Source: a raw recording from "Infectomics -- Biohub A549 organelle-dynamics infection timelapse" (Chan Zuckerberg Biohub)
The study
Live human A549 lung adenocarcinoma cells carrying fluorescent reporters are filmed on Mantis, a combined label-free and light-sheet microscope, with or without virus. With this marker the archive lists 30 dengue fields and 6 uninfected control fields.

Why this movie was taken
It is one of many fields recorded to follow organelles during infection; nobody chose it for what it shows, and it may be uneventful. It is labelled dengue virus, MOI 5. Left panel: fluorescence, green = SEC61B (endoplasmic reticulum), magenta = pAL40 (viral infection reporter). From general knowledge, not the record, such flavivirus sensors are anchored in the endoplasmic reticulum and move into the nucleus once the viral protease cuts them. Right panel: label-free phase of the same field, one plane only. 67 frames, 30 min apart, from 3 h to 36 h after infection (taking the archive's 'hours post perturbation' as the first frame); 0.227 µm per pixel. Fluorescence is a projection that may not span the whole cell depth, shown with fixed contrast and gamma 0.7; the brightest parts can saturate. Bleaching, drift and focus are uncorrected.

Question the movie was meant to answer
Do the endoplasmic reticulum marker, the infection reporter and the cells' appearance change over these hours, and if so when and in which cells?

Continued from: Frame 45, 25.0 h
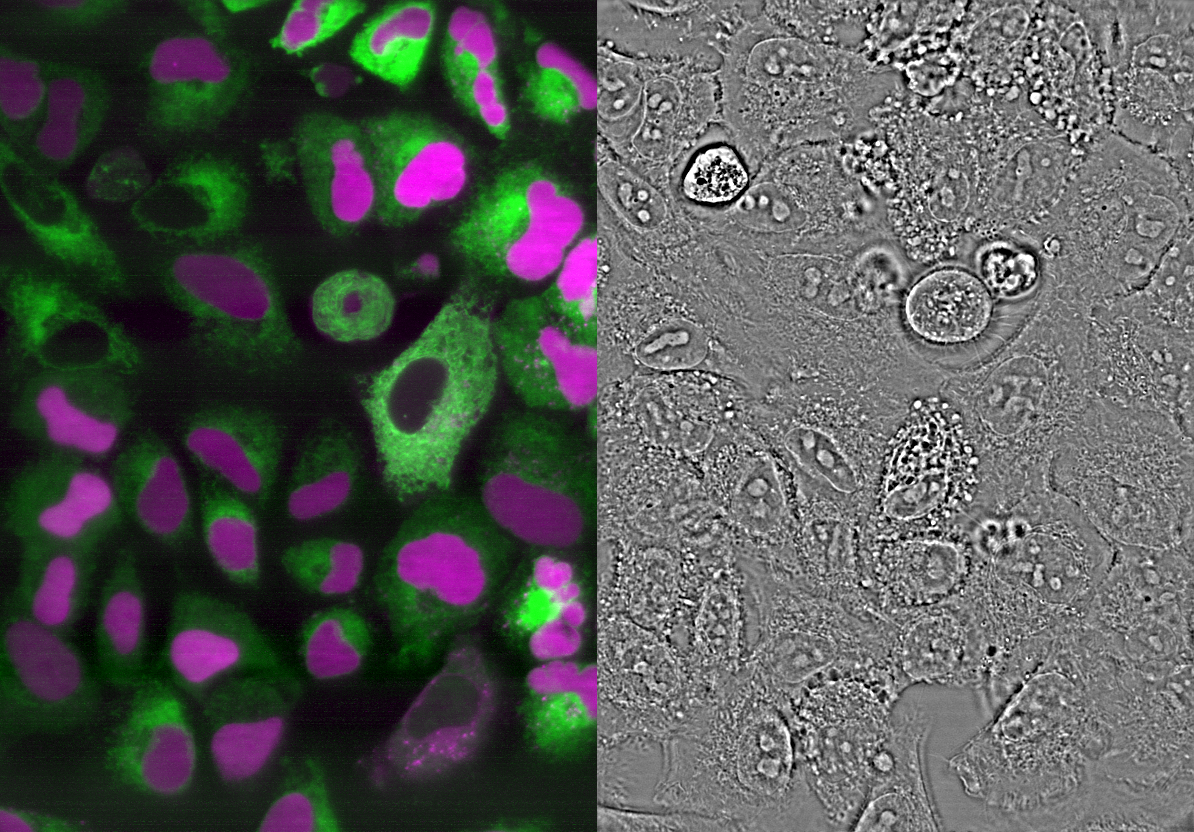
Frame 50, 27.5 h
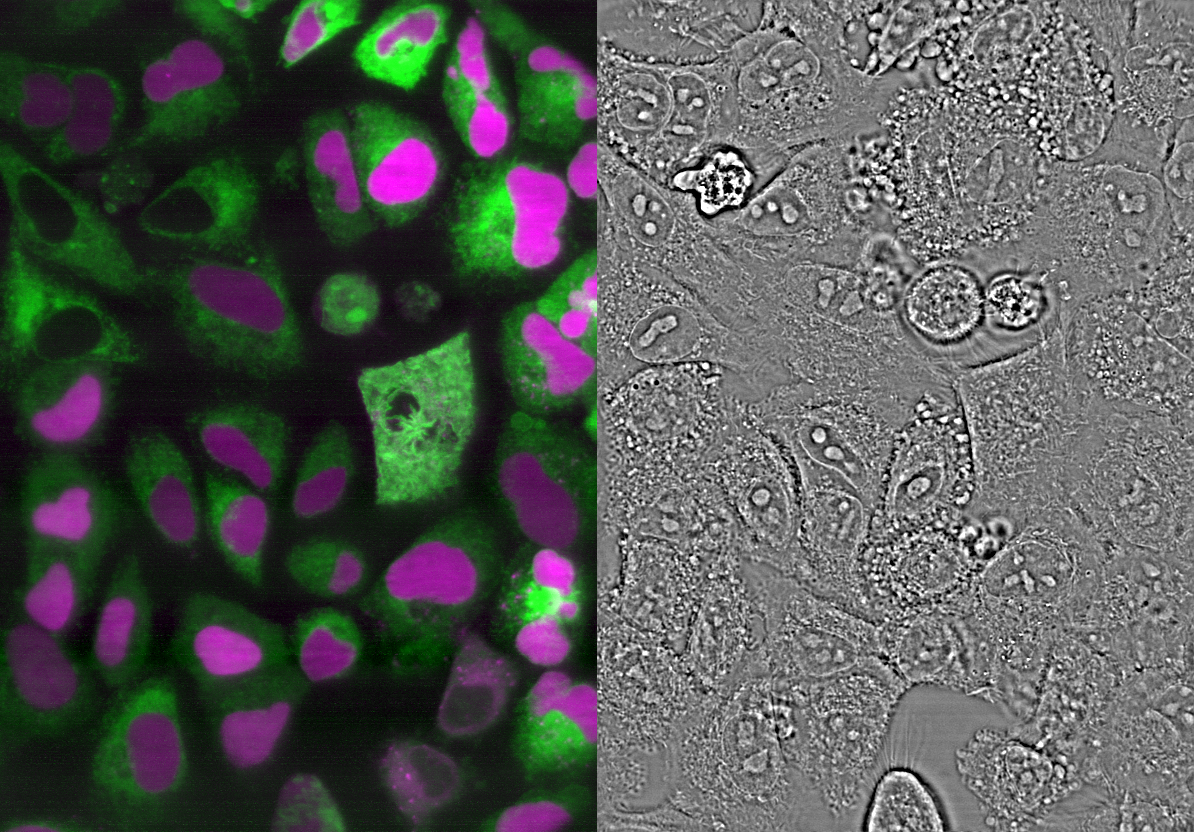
Two cells that kept dark nuclei now reach mitosis, and one tests the sensor. The puncta-rich cell contracts at 26.5 h and is two daughters by 27.0 h. At 27.5 h their pAL40 stays in the cytoplasm and around dark nuclei. Converted cells refill their nuclei on this timescale, so most sensor here is probably still uncut and membrane-bound, which argues against division alone causing nuclear loading.

The tall cell's nucleus stays smooth until an ER-marked fold crosses it at 27.0 h. By 27.5 h SEC61B fingers radiate into the nuclear space while the cell remains spread, probably envelope breakdown with ER threading between condensed chromosomes. A converted cell at the lower edge also rounds, its pAL40 becoming diffuse, probably starting mitosis.

The SEC61B-rich sphere has not divided in 2.5 h: its clearing disappears and its ER clumps. My mitotic reading now needs arrest or failed division added, and dying is equally possible. The vacuolated cell loses most of its vesicles by 27.0 h, so that stress was reversible.

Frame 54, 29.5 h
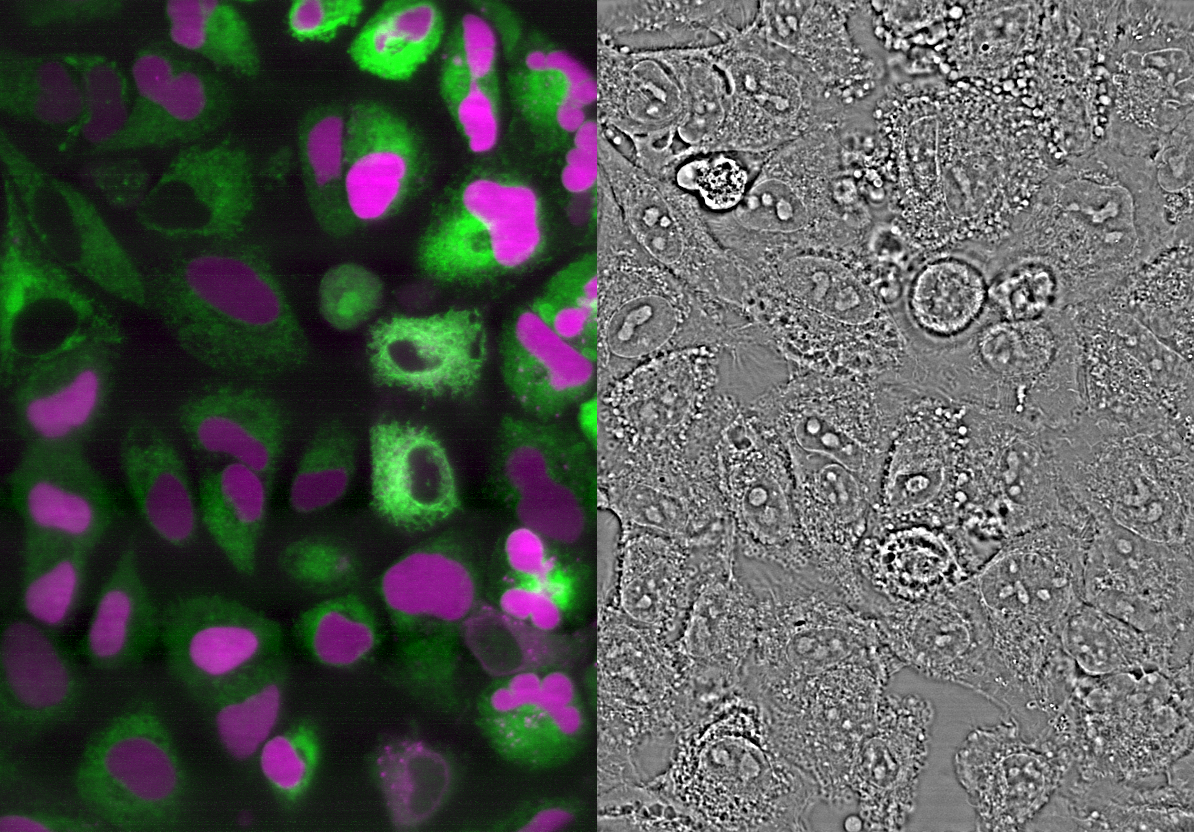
The tall cell's division strengthens the case that nuclear loading needs prior sensor release. Its ER-threaded nucleus of 27.5 h did mark mitotic entry: by 28.0 h it was an hourglass in cytokinesis, its ER stacked in curved layers, and by 28.5 h two spread daughters had SEC61B-rimmed nuclei. A few ER-marked specks lie within those nuclei, perhaps trapped membrane. Both enlarge but stay dark at 29.5 h, with faint pAL40 following the ER, as expected of uncut sensor. The puncta-rich cell's daughters also remain dark 2.5 h after division. By contrast, the converted lower-edge cell's visible daughter fills its nucleus by 28.5 h, so it inherited mobile sensor.

The cell that vacuolated near 25 h stays recovered, with an intact pAL40-positive nucleus. Its lower neighbour, one of the daughters born at 14.5 h, now contracts from 28.0 h into a refractile, vacuole-ringed body while its nuclear pAL40 shrinks stepwise and is almost gone by 29.5 h, more gradually than in mitosis. It is probably losing nuclear integrity, or shifting out of the imaged depth. The SEC61B-rich sphere still neither divides nor spreads, making arrest or death likelier.

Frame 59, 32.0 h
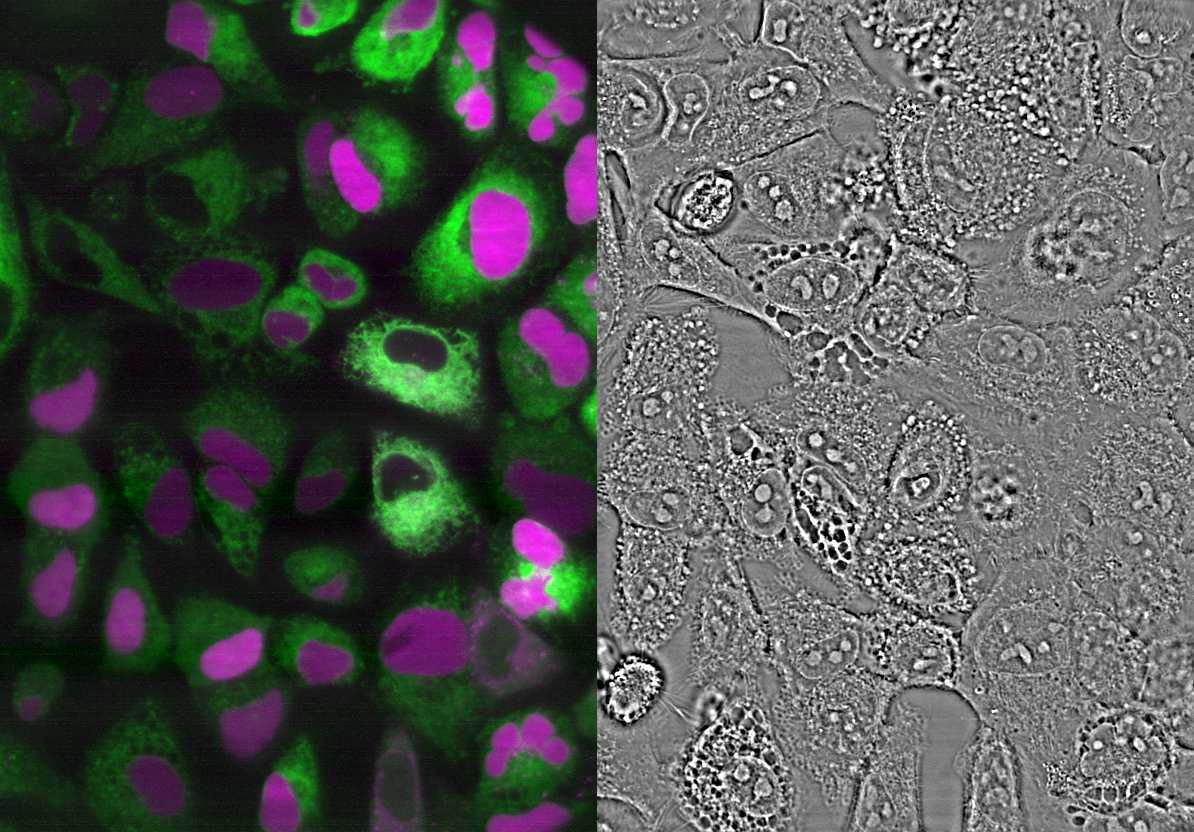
Two cells I had nearly written off persist. The SEC61B-rich sphere, rounded since about 25 h, blebs at 30.0 h and yields two small cells by 30.5 to 31.0 h. Both flatten by 32.0 h with SEC61B-rimmed, pAL40-positive nuclei, so the sphere was probably in prolonged mitosis, and my leaning toward arrest or death was wrong. The vacuole-ringed cell stays contracted, but a small, lobed pAL40-positive nucleus is visible in it again from 30.0 h. Its nucleus may have moved out of the imaged depth or briefly leaked.

Several other converted cells develop large vacuoles from about 30.0 h, with SEC61B forming a mesh around the dark spaces. These could be swollen ER or endosomal compartments; the marker cannot separate them, and infection is only a possible cause. A lower-left converted cell contracts at 31.5 h into a refractile body with little pAL40 left, its fate open.

The tall and puncta-rich cells' daughters keep dark nuclei about 3.5 and 5 h after division, reinforcing that mitosis alone does not load them.

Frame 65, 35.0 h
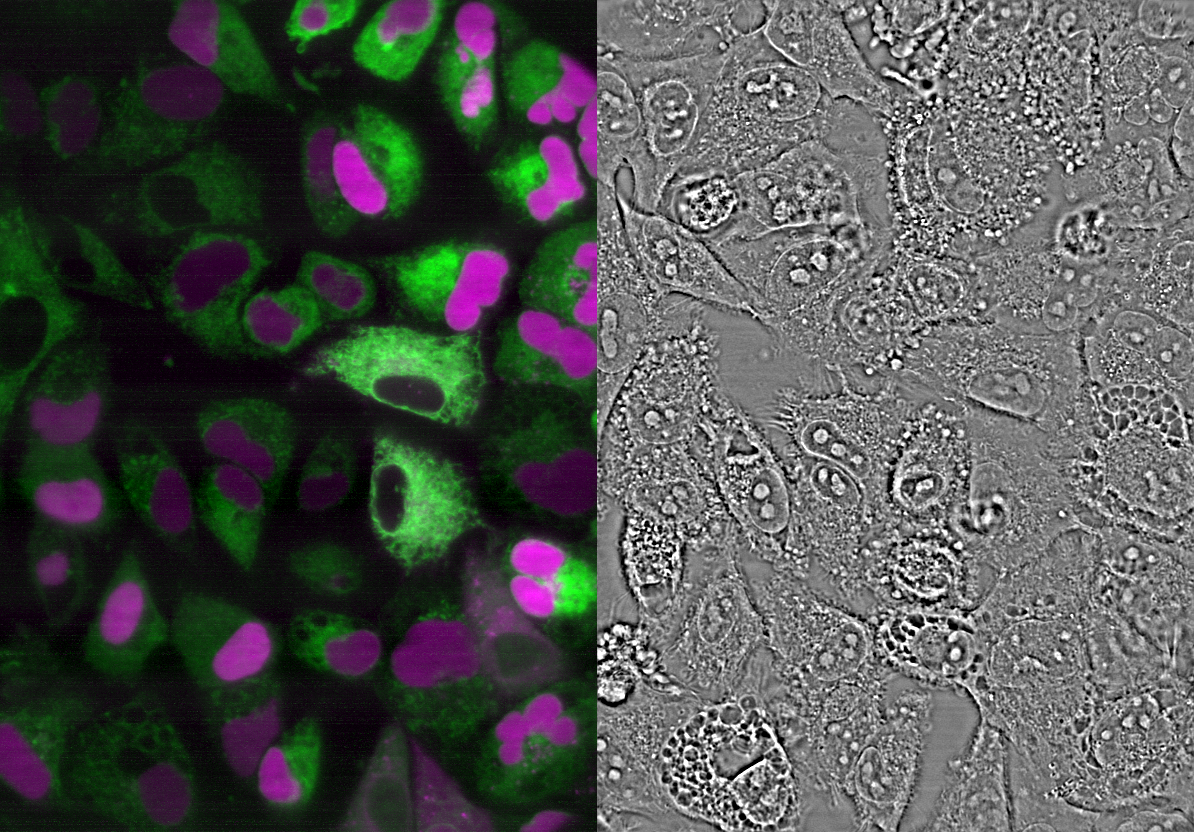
Mitosis again redistributes sensor freed earlier. A large upper-right cell with one of the strongest pAL40 nuclei spills the signal throughout its body by 32.5 h, while SEC61B membrane invades the nuclear space, so its envelope has probably opened before rounding. It is compact at 33.0 h and two cells by 33.5 h, both nuclei already refilled. By 35.0 h these nuclei are brighter but lobed, so import again outpaces recovery of nuclear shape. The tall and puncta-rich cells' daughters remain dark about 6.5 and 8 h after division, suggesting little sensor release in either lineage.

The lower-left contracted cell breaks into refractile blebs without respreading, so it probably died. A converted cell above it loses much of its nuclear pAL40 by 34.5 h and has contracted around a small pAL40-positive nucleus at 35.0 h; mitosis or death remains possible.

Vacuoles clear from two central cells but grow in others, with SEC61B meshed around them. Vacuolation is therefore reversible in some cells, and its link to infection remains unproven.

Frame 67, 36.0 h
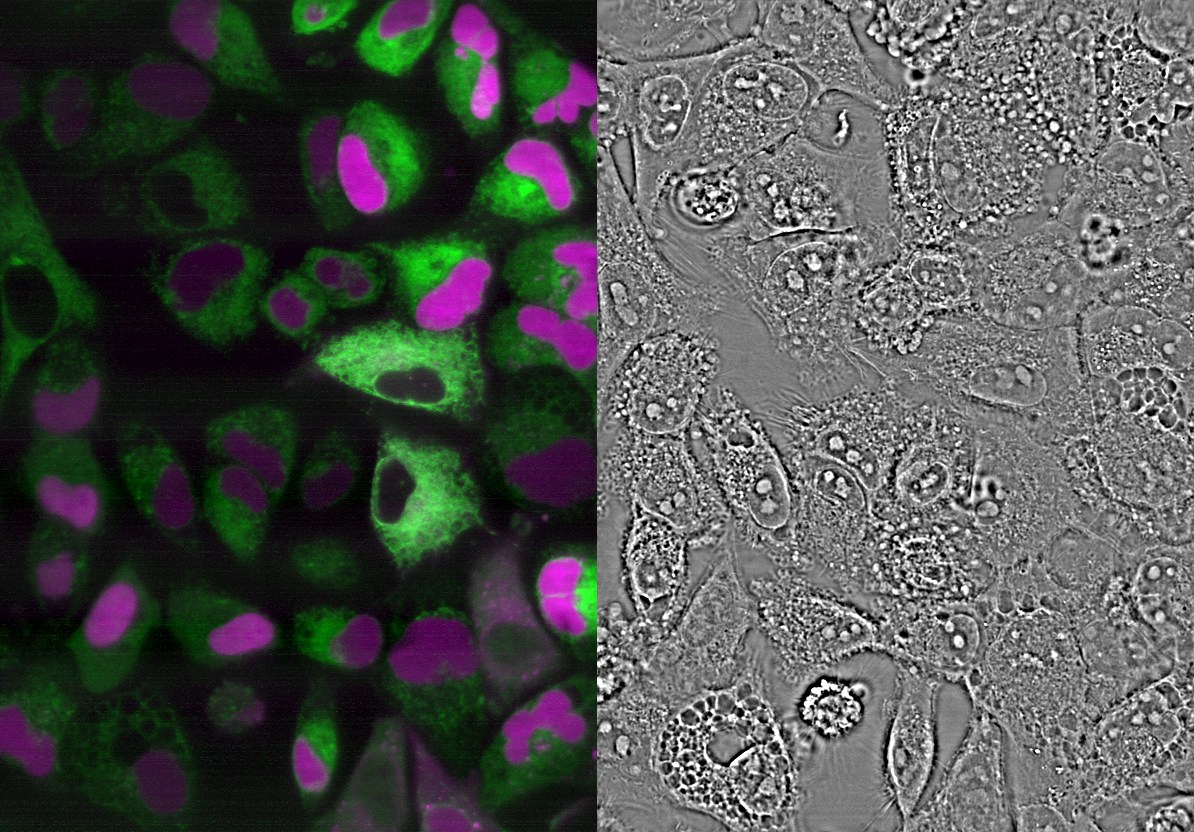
Cell loss dominates the final hour, while sensor conversion barely changes. A converted cell at the lower edge still holds nuclear pAL40 at 35.5 h, although its body has already contracted and roughened. By 36.0 h it is a refractile ball with weak SEC61B and little pAL40, probably dying as its nucleus loses integrity. A small spindle-shaped cell on the left also leaves its place by 35.5 h beside refractile material, perhaps detaching or dying; it carries SEC61B but almost no pAL40, so its infection state cannot be read.

The contracted left-edge cell regains a broader pAL40-positive nucleus, favouring transient contraction over the mitosis or death I left open. Vacuoles clear from a central lower cell, persist in its lower-left neighbour and appear at the upper right. The nucleus once brightest in the sheet is now among the dimmer converted ones, so freed sensor does not persist at a fixed level.

The tall and puncta-rich cells' daughters remain dark about 7.5 and 9 h after division, although their neighbours are converted. Release is therefore cell-specific, as expected of protease activity. Uninfected fields show no such release to 36 h, so general leak is unlikely, though those wells look different.

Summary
The reporter moves from ER to nucleus in most cells, as expected if dengue protease, made at the ER, cuts an ER-anchored sensor. At 3 h, pAL40 overlaps SEC61B and no measurable nucleus exceeds its cytoplasm. About a fifth do by 9.0 h, half by 10.5 h, two-thirds by 12.0 h and over four-fifths by 16.5 h; the fraction then changes little. A similar sensor in dengue-infected U2OS cells began translocating near 8 h and was half-maximal near 14 h (PMC9640912).

Cells keep dividing. In converted cells, mitosis spills nuclear pAL40 and daughters refill their nuclei, often within 30 min, so freed sensor is mobile. The puncta-rich and tall cells divide around 27 and 28 h into daughters whose nuclei stay dark to 36 h. Division alone therefore does not load nuclei. The brightest nucleus loses most of its pAL40 after 20 h without dividing while others stay bright, so nuclear signal does not record accumulated infection.

Scattered cells bleb and die from about 15 h, some with bright nuclei and some without. Large vacuoles become prominent from about 30 h, but clear again in some cells. Most cells keep a continuous ER to the end.

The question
The movie answers this largely for the reporter: compare 3.0 h (nuclei dark), 9.0 h (a subset bright) and 16.5 h (most bright). Another dengue field, in well D4, converts on a similar schedule. Two uninfected fields, and a well labelled dengue whose label is doubtful, do not convert despite dividing cells, so leak or imaging time is an unlikely cause. The match is imperfect: the uninfected wells look different, and a dengue-labelled well in their row did not convert either. Dengue is thus the best explanation, not a proven one.

SEC61B shows no consistent change tied to conversion. It dims in the uninfected fields too, which suits bleaching, and no ER increase like that reported in U2OS cells (PMC9640912) is evident. Deaths and vacuoles are not shown to be viral; deaths also occur in uninfected fields, and large vacuoles in the doubtful, non-converting one.

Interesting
1. Sister cells part ways. The SEC61B-bright cell that divided at 4.5 h gave one daughter whose nucleus filled from about 13 h as its cytoplasm emptied, and a tall one whose nucleus stayed dark with cytoplasmic sensor retained. I am confident of the pattern, not the cause: the tall lineage and the puncta-rich one may be uninfected, block replication, or carry sensor that cannot be cut. Staining for viral RNA and NS3 after filming would separate these.

2. One SEC61B-rich cell, the converted daughter above, stayed round from about 25 to 30 h, with ER layered around a clearing, then produced two cells with pAL40-positive nuclei. This is probably prolonged mitosis. A DNA label, and mitotic timing in infected and control cells, would show whether infection matters.

3. Vacuoles ringed by SEC61B mesh grew and cleared within hours. They may be swollen ER or endosomes pressing ER aside; their reversibility is fairly clear in several cells, their identity is not. An ER-lumen marker with an endosomal marker would distinguish them, and a replication-blocked control would test dependence on infection.

